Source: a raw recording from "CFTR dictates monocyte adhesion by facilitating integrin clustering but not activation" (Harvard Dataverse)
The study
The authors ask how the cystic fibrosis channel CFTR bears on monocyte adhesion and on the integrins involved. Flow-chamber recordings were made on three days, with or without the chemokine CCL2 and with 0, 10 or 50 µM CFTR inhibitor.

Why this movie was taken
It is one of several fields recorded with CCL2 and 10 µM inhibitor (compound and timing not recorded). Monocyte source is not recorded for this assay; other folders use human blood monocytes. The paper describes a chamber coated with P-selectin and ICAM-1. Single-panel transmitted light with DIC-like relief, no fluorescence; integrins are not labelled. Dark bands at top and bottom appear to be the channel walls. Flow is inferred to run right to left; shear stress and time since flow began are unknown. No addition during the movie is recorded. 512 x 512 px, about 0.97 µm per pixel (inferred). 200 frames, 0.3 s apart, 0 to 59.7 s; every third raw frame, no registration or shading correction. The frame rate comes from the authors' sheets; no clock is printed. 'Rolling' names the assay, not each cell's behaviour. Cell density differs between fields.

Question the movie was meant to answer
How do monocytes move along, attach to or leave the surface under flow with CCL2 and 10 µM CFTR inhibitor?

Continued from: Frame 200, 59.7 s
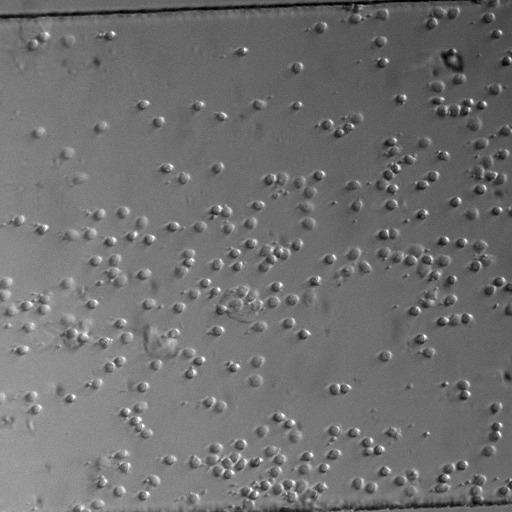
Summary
Monocytes reach the surface from the stream and roll as short-lived bonds, in general between PSGL-1 and P-selectin, break behind and form ahead. Chemokine-activated integrins binding ICAM-1 can then arrest them. This field held both states throughout. About four in five cells, including nearly all broad, faint and probably flattened ones, kept their places from 0 to 59.7 s. A compact minority rolled, mostly at about 1–10 µm/s with one sustained run near 25 µm/s, alternating creeps with skips of up to about 20 µm or more, as expected when few tethers carry the load.

Exchange with the stream continued, with probable captures near 7.5, 8.4, 20, 34, 37, 51 and 52.5 s, mostly beside a tiny body or a cell already on the surface, and losses near 6, 19, 34 and 38 s. Other sudden appearances were rollers skipping past held cells. A roller that had stalled against a held pair for over three seconds was lost at 50–51 s. Held cells often delayed rollers, which usually slipped past; groups loosened and repacked around 49–54 s. The system looks like steady turnover over a stable adherent layer, with no strong trend over the minute.

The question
The movie answers partly. With CCL2 and 10 µM inhibitor, most visible monocytes are held, while a minority roll in bursts, are captured or detach. The 0.0, 25.2, 38.4, 51.0 and 59.7 s frames show the same broad cells in place while compact cells between them rearrange. Skips are clearest at 46.2–46.5 and 54.0–54.3 s, and loss at 38.1–38.4 s. No roller clearly arrests or takes up a new lasting place, so most arrest probably preceded recording. CFTR loss is reported to impair integrin clustering and adhesion [PMC13685610], yet holding is common here. That is no test of the inhibitor: counted the same way, cells held for the minute make up about 81% here and 67% in a sister field, about half in one field with CCL2 alone, 22% in one with 50 µM inhibitor alone, and 6% and 61% in two fields with neither, so single fields vary too much. The movie cannot show which integrin holds the cells; matched fields with known shear and timing are needed.

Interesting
1. "Held" and "rolling" may form a continuum. One apparently stationary compact cell below the centre shifts about 5 µm downstream over the minute, while two others creep for the whole minute at about 1.6 and 1.9 µm/s, one of them passing a held cell without stopping. Slow bond turnover or partial integrin engagement could explain this; in neutrophils and HL60 cells, ICAM-1 slows rolling on P-selectin and lengthens stops [PMC10164934]. I am confident of the motion, not the cause. Full-rate tracking with P-selectin or β2-integrin blockade would test it.

2. One compact cell may stop gradually. Beside a small group in the upper channel, it shifts about 6 µm by 25.2 s, then only a few micrometres more. This qualifies the earlier lack of arrest candidates, but neighbours may block it; confidence is low to moderate. Activation-reporting integrin antibodies and a shear increase could separate the two.

3. A sheet around a central cell clump changes from angular to rounded between 38.4 and 39.0 s, and loosens again after about 54 s, each time as an edge cell shifts. A faint cap-shaped body, present from at least 18.6 s, crosses much of the field in stops and drifts, pausing at cells. Either may be dying-cell membrane; the sheet could also be extracellular DNA or matrix trapping monocytes. I am confident of the changes, unsure of identities; viability, DNA and platelet stains would help.

